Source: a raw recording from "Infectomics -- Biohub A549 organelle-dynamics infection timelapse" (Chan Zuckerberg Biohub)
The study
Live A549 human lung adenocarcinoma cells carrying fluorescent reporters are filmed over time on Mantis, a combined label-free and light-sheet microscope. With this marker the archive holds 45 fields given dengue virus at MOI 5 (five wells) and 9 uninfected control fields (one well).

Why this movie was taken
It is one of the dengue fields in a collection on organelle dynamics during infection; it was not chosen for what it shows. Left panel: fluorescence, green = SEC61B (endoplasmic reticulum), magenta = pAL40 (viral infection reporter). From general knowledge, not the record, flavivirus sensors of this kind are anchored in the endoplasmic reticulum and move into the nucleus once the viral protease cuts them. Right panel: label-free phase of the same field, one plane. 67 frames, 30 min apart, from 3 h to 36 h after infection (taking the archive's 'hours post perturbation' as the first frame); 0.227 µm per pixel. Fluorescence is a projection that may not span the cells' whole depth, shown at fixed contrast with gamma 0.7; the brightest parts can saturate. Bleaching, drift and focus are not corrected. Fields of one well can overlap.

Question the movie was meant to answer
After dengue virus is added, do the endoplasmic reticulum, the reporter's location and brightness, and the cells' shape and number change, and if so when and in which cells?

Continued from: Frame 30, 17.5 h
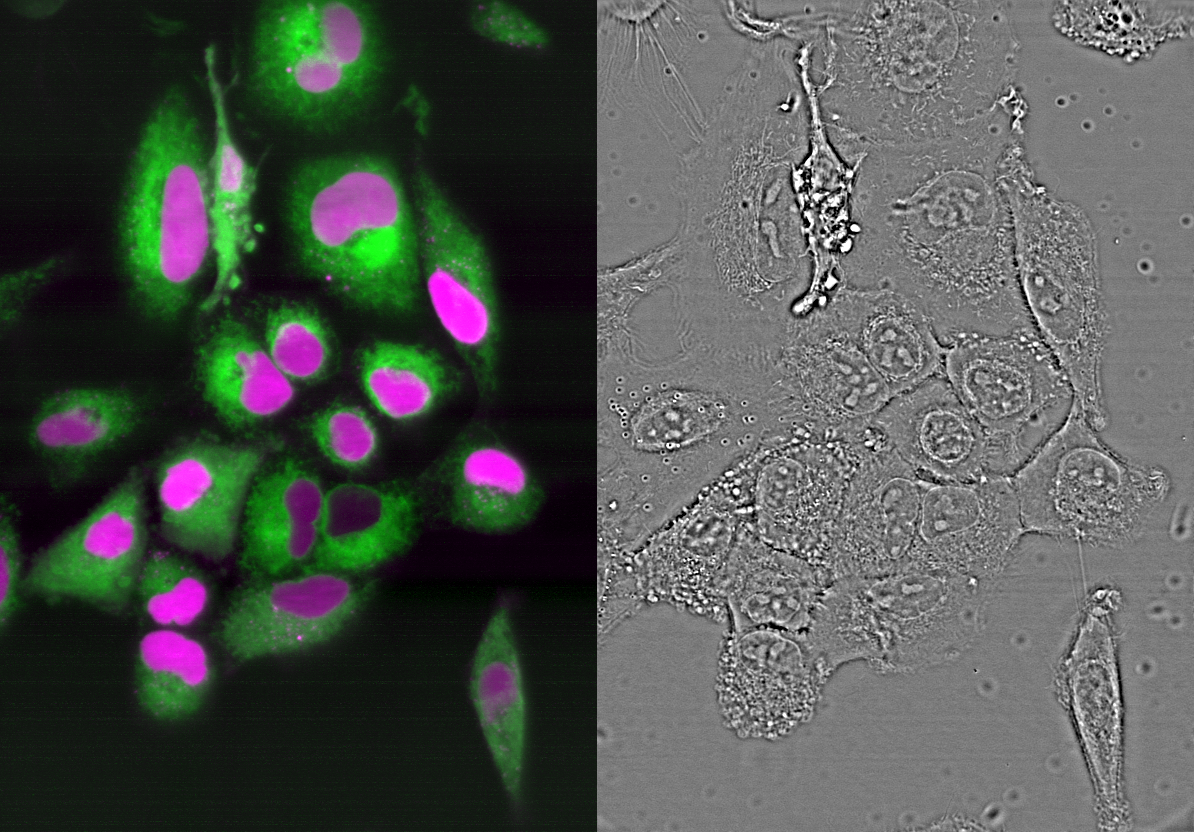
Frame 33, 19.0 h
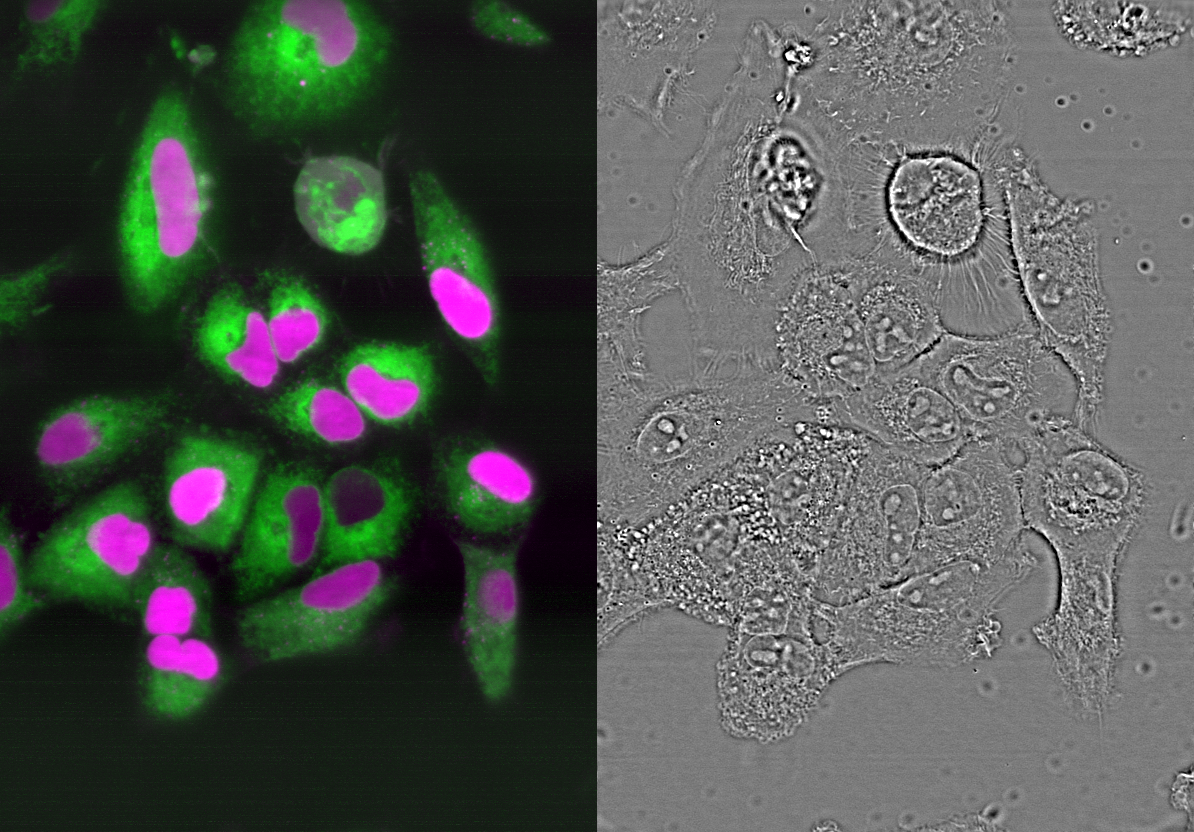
The upper right cell with the lobed nucleus now enters mitosis. It is still spread with nuclear pAL40 at 18.5 h, but by 19.0 h it is a smooth sphere on retraction fibres, with reporter dispersed through the cytoplasm and a dark, probably chromosome-filled centre. The fibres and absence of blebs distinguish it from the earlier death. Its dense SEC61B patch persists as coarse bright masses, so this ER aggregate, like the polygonal cell's rings, survives mitotic entry. Dense patches like this also appear in other dengue fields by now but are scarce in uninfected cells with the same SEC61B marker, so infection is a likelier cause than overexpression alone.

The dying cell contracts to a compact body by 18.5 h and a fragmented remnant by 19.0 h, while its SEC61B and reporter signals fade. Membrane rupture, degradation or lifting out of the imaged depth could explain that loss. Its neighbour stays spread.

The central cells' daughters spread and enlarge their reporter-filled nuclei, consistent with post-mitotic import. The darker SEC61B-rich daughter remains nearly reporter-free beside its weakly positive sister, so cleavage is still uneven even between sisters.

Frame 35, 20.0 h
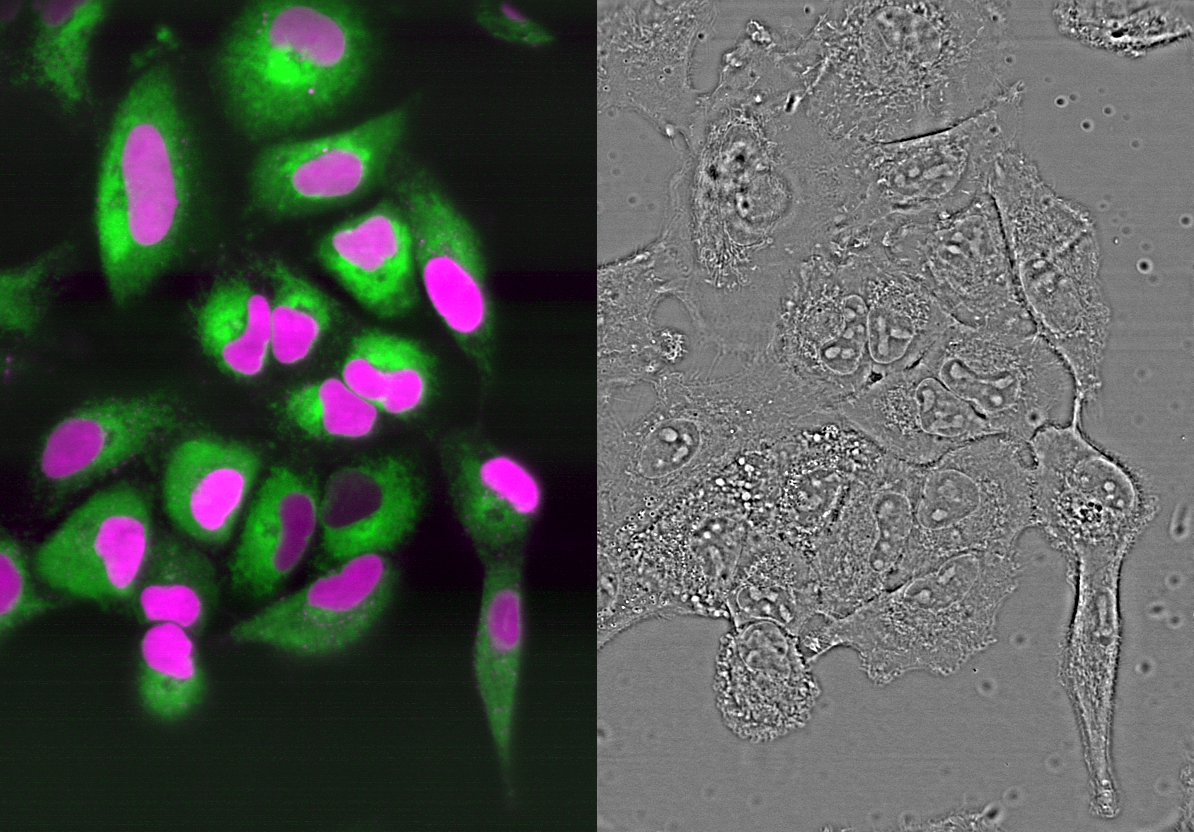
The upper right cell has completed mitosis, and its daughters re-import pAL40 quickly. By 19.5 h they have separated and begun to spread, with soluble reporter still filling the cytoplasm and only weakly enriched in nuclei. By 20.0 h it is concentrated in both nuclei, consistent with envelopes resealed and transport resumed. The dense SEC61B masses enter both daughters at 19.5 h, more in the lower one, but by 20.0 h the discrete clumps have given way to smoother ER. Thus the aggregate survives mitotic entry but not clearly mitotic exit; dispersal or a change in depth could explain this.

The dead cell's remnant stays with its surviving neighbour. It sits against that cell at 19.5 h and by 20.0 h appears as a granular, defocused body over or within it, having lost its SEC61B and reporter signals, so adhesion or engulfment is possible. The narrow cell at the lower right draws out a long tail, consistent with migration or traction. One lower left cell compacts but keeps reporter nuclear, so it has not visibly entered mitosis. The darker SEC61B-rich daughter remains nearly reporter-free.

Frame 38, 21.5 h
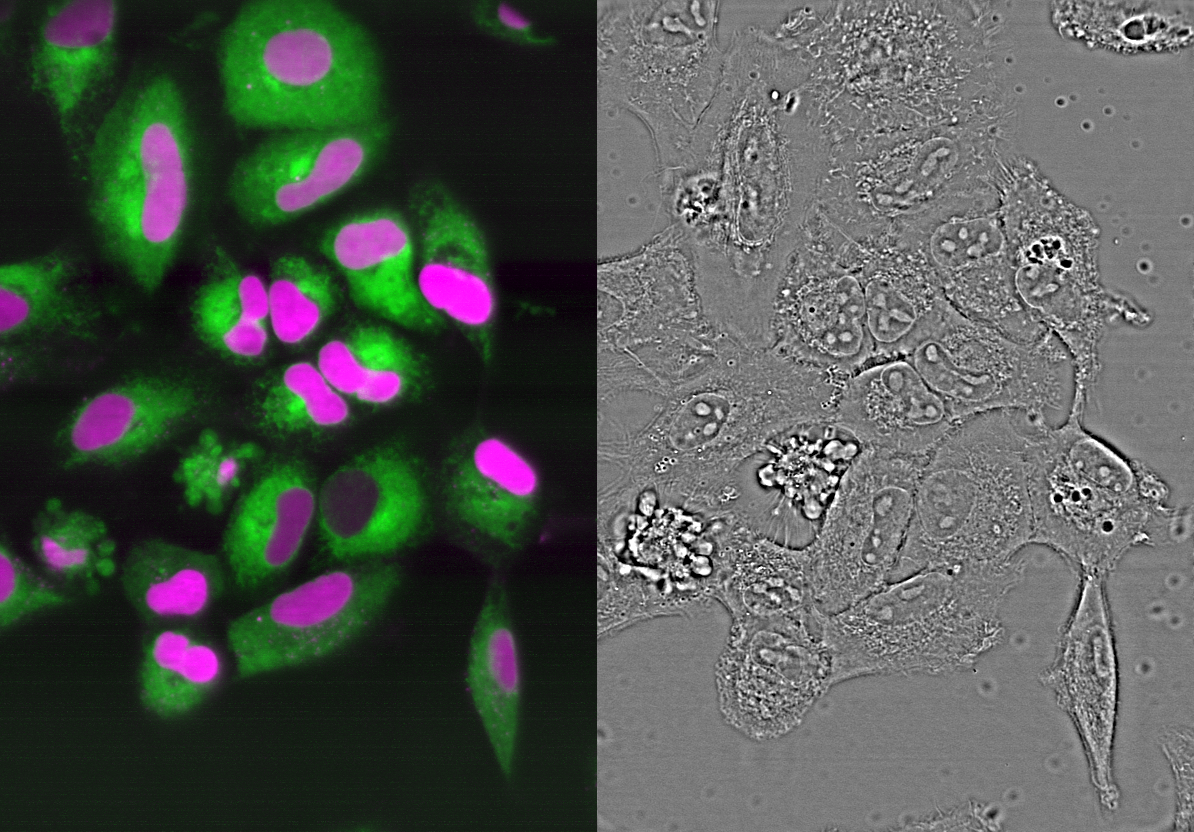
Two adjacent sister cells now die almost together, on the lower left side beside the SEC61B-rich pair. They are the daughters of the polygonal cell that carried SEC61B rings. Both are still spread with very strong nuclear pAL40 at 21.0 h, one with a newly long, curved nucleus. By 21.5 h each is a shrunken cluster of SEC61B-containing blebs around a small, probably condensed nucleus that keeps some reporter. This again suggests apoptosis. Their cytoplasm was already crowded with phase-visible vesicles or droplets at 20.0 h, so stress may have preceded collapse. Sisters share their mother's infection history, inherited ER and cell-cycle timing, so a common lineage is the simplest reason for the synchrony, though local stress is not excluded. Strong reporter fits virus-induced death, but equally bright neighbours survive.

Dark perinuclear vesicles also become prominent in the bright cell at the cluster's right side, resembling those in the bright cell below it; vacuoles or lysosomes are possible. The topmost cell loses its dense juxtanuclear ER patch as its ER becomes more even, and the darkest SEC61B-rich daughter remains only faintly reporter-positive. The earlier corpse persists as a granular body beside the surviving upper cell.

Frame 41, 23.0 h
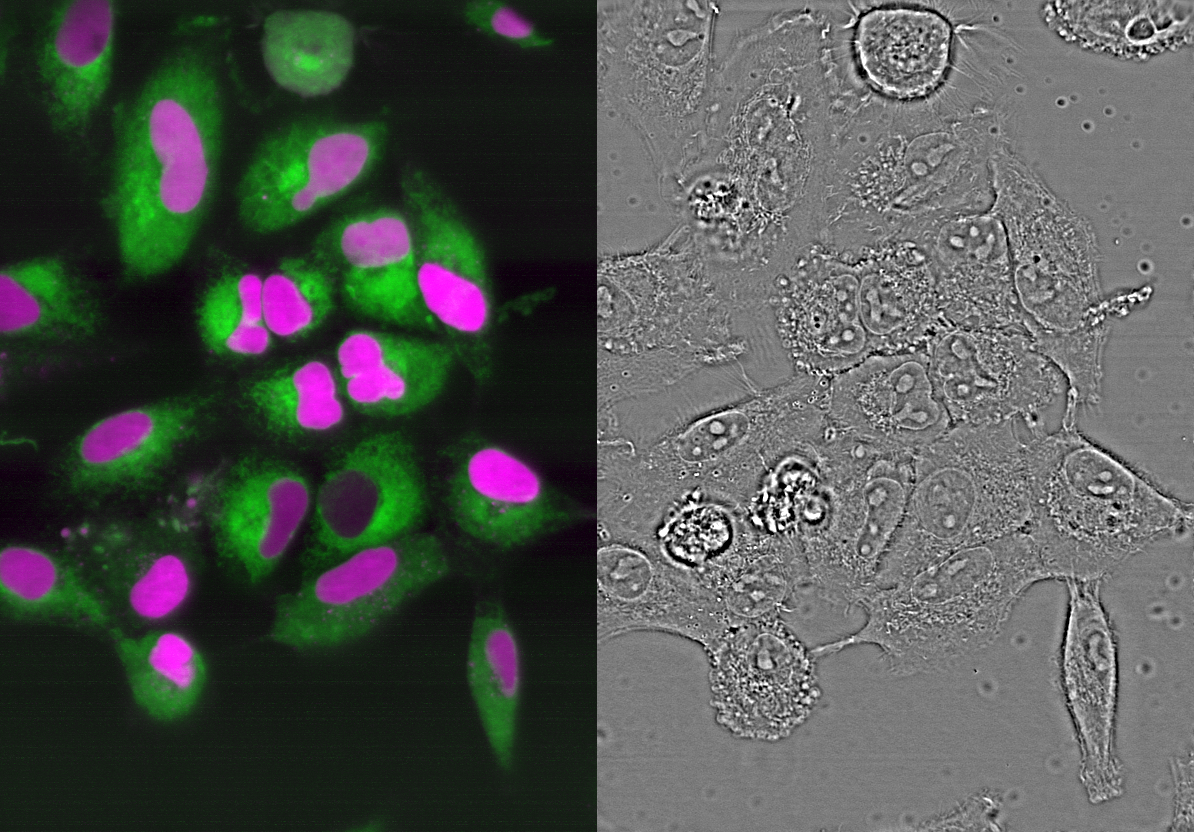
The two dying sisters at the lower left now break up in a way that strengthens the case for apoptosis. By 22.0 h their blebs have drawn in to compact bodies and the nuclear pAL40 has split into several bright fragments, as expected of nuclear fragmentation. SEC61B and reporter then fade and are nearly gone by 23.0 h, although phase still shows both corpses. Leakage, degradation or lifting out of the imaged depth could explain this. Their bright neighbours remain spread.

The topmost cell enters mitosis by 22.0 h, round on retraction fibres with its reporter dispersed. It is still undivided at 23.0 h, longer than most earlier divisions here. Two central SEC61B foci at 22.5 h may be ER near spindle poles, so this could be slow alignment or arrest.

The dark vesicles in the two right-hand cells disappear from phase, suggesting transient vacuoles or a focus change. The granular corpse stays attached to the surviving upper cell, so dead cells here are not quickly cleared.

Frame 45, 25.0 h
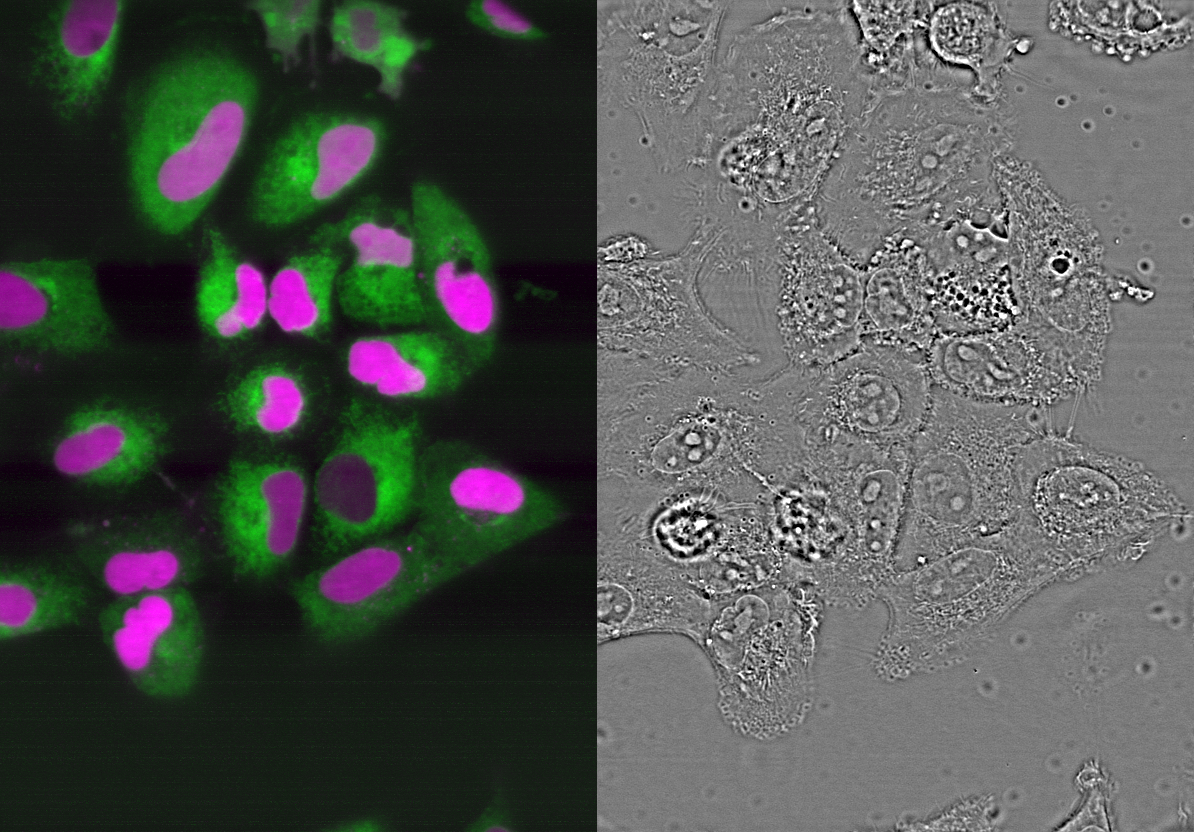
The topmost cell finally leaves mitosis, so its delay was not a permanent arrest. It is round from 22.0 through 24.5 h, then at 25.0 h two irregular, blebbing bodies lie side by side. At least one holds a reporter-positive nucleus amid uneven ER. Slow chromosome alignment could explain the delay, but whether both daughters are viable is not yet clear.

Some strongly reporter-positive cells now vacuolate. In the bright cell at the cluster's right side, a round body excluding SEC61B and reporter appears by 24.0 h and dents the nucleus by 24.5 h. Its left-hand neighbour fills with dark vesicles from 24.5 h, and its nucleus is distorted by 25.0 h. Swollen endolysosomes, lipid droplets or, for the single body, engulfed debris are possible; infection stress is plausible but unproven.

The narrow cell retracts to the lower field edge by 24.5 h, leaving long retraction fibres, and by 25.0 h its tip is pushing back in. The visible part still shows concentrated reporter rather than the dispersed signal of a mitotic cell, so this is probably a change of migration direction. The darkest SEC61B-rich daughter gains nuclear reporter slowly but stays far dimmer than its sister, and no new death is clear.

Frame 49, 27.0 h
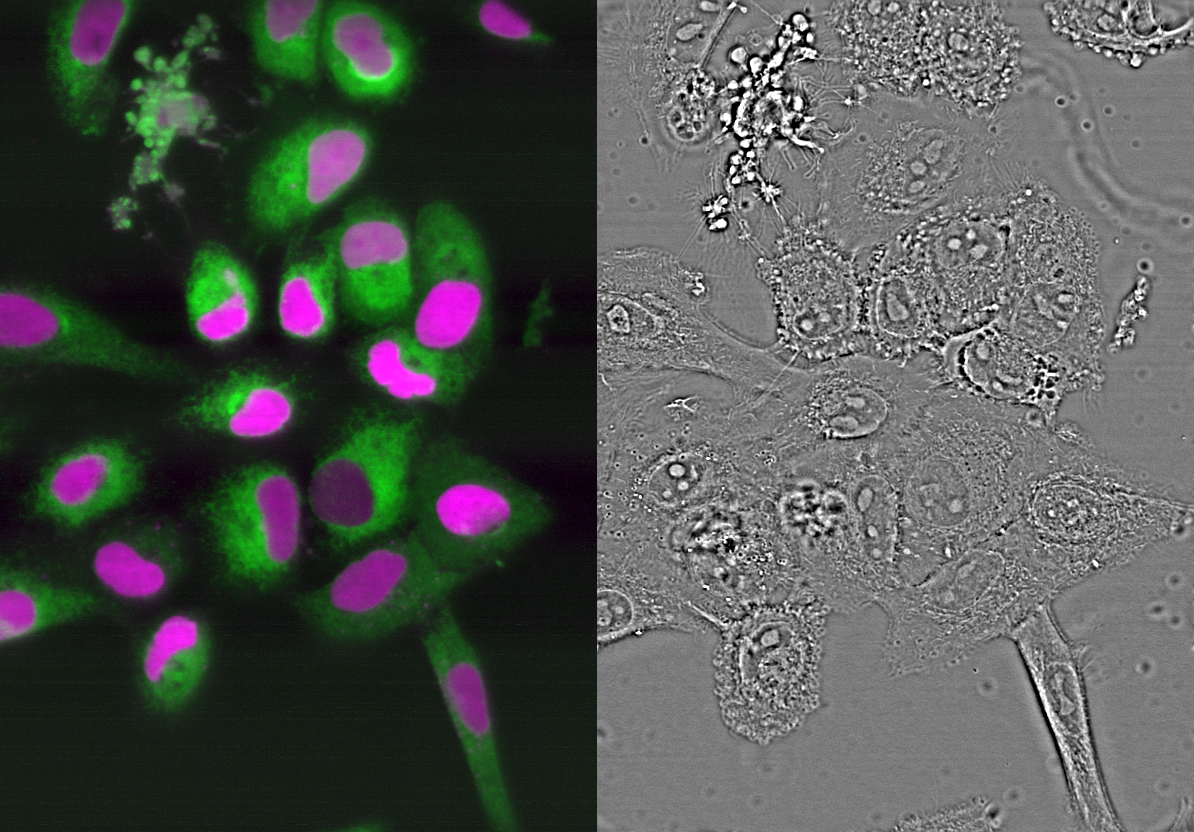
The large upper cell that outlived its neighbour now dies too. It is still spread at 25.5 h, with only a pale patch in its nuclear pAL40. By 26.0 h it has collapsed into SEC61B-filled blebs on retraction fibres. Its reporter lies in several clumps at 26.5 h, then fades by 27.0 h as the blebs string out into beads. This repeats the earlier apoptosis-like sequence. Its nuclear reporter was again only moderate, so brightness still does not predict death. The older granular corpse remains beside it.

Vacuolation proves reversible. The right-hand bright cell loses its round body by 26.0 h, and its neighbour's vesicles clear by 27.0 h; both nuclei regain smooth outlines. The bright cell below them instead retracts by 27.0 h, its nucleus curved and lobed beside new dark vesicles, probably under stress but alive.

The topmost cell's daughters have respread with reporter-positive nuclei by 25.5 h, so the slow mitosis yielded two cells that remain alive. The narrow cell crawls back to the cluster with a single interphase nucleus. The darkest SEC61B-rich daughter is now weakly positive: its nuclear reporter has roughly doubled since 21 h but is still under half its sister's, as expected of late or slow cleavage.

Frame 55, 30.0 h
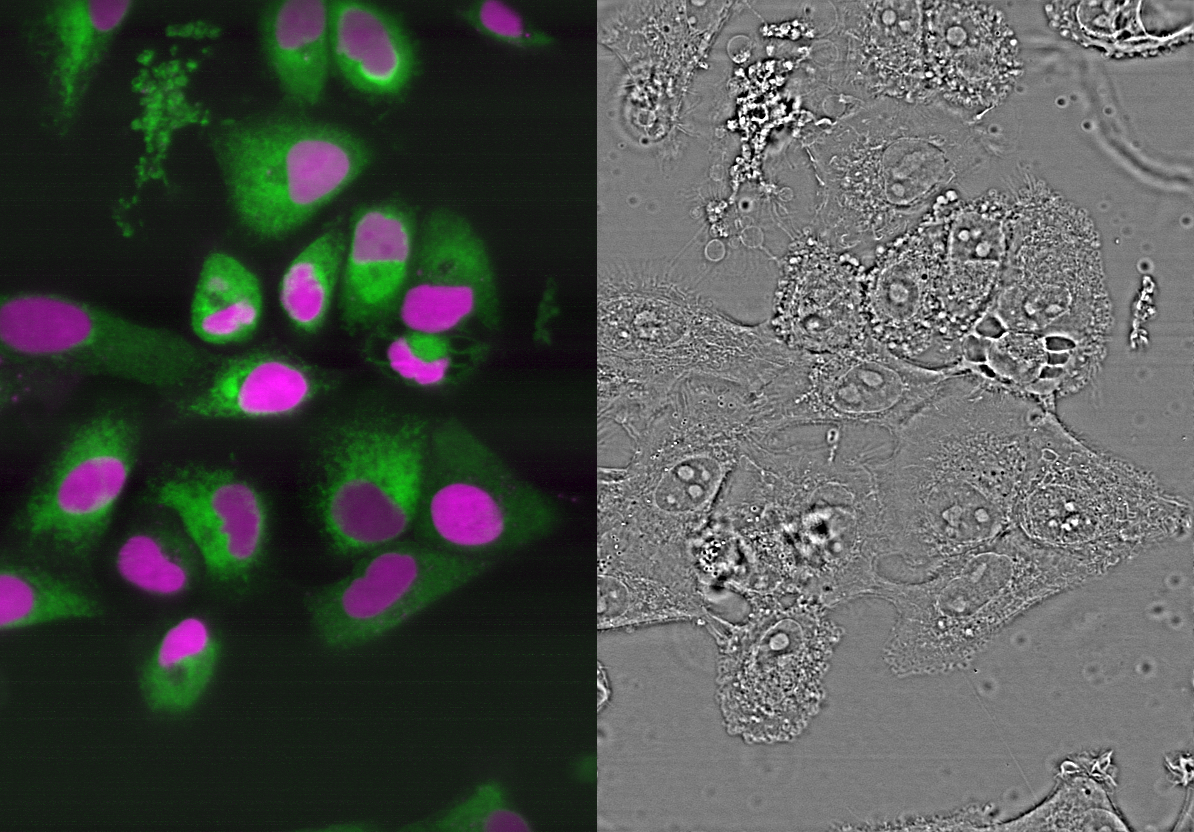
The bright cell at the cluster's right side that retracted at 27.0 h now vacuolates far more severely than its neighbours did. By 28.0 h large clear compartments fill its periphery, leaving SEC61B only as thin septa. From 28.5 h the remaining ER condenses into a dense patch pressed against a compact, indented nucleus. The septa could be walls of dilated ER, as in paraptosis-like stress, or ER squeezed between swollen endolysosomes. The swelling peaks at about 28.5-29.0 h and is already receding by 30.0 h. Virus is a plausible cause, but the cell keeps its nuclear pAL40 and is not clearly dead.

The upper dead cell loses its reporter by about 29.0 h while SEC61B-containing beads persist and phase shows pale, swollen vesicles. Soluble fragment leaking through failing membranes would explain this, probably secondary necrosis.

Nuclear pAL40 in living cells is now dimming, by about 30% since 27 h in the previously brightest nucleus. Uninfected cells dim by some 12% over the same interval, so bleaching explains only part; lower synthesis, turnover or leakage could add to it. One SEC61B-rich sister leaves the other, and its nucleus becomes scalloped beside the corpses, so pressure or engulfment is possible; the other remains the least reporter-positive. The narrow cell crawls to the lower edge, its tail thinning and releasing by 29.5 h. I see no new mitosis.

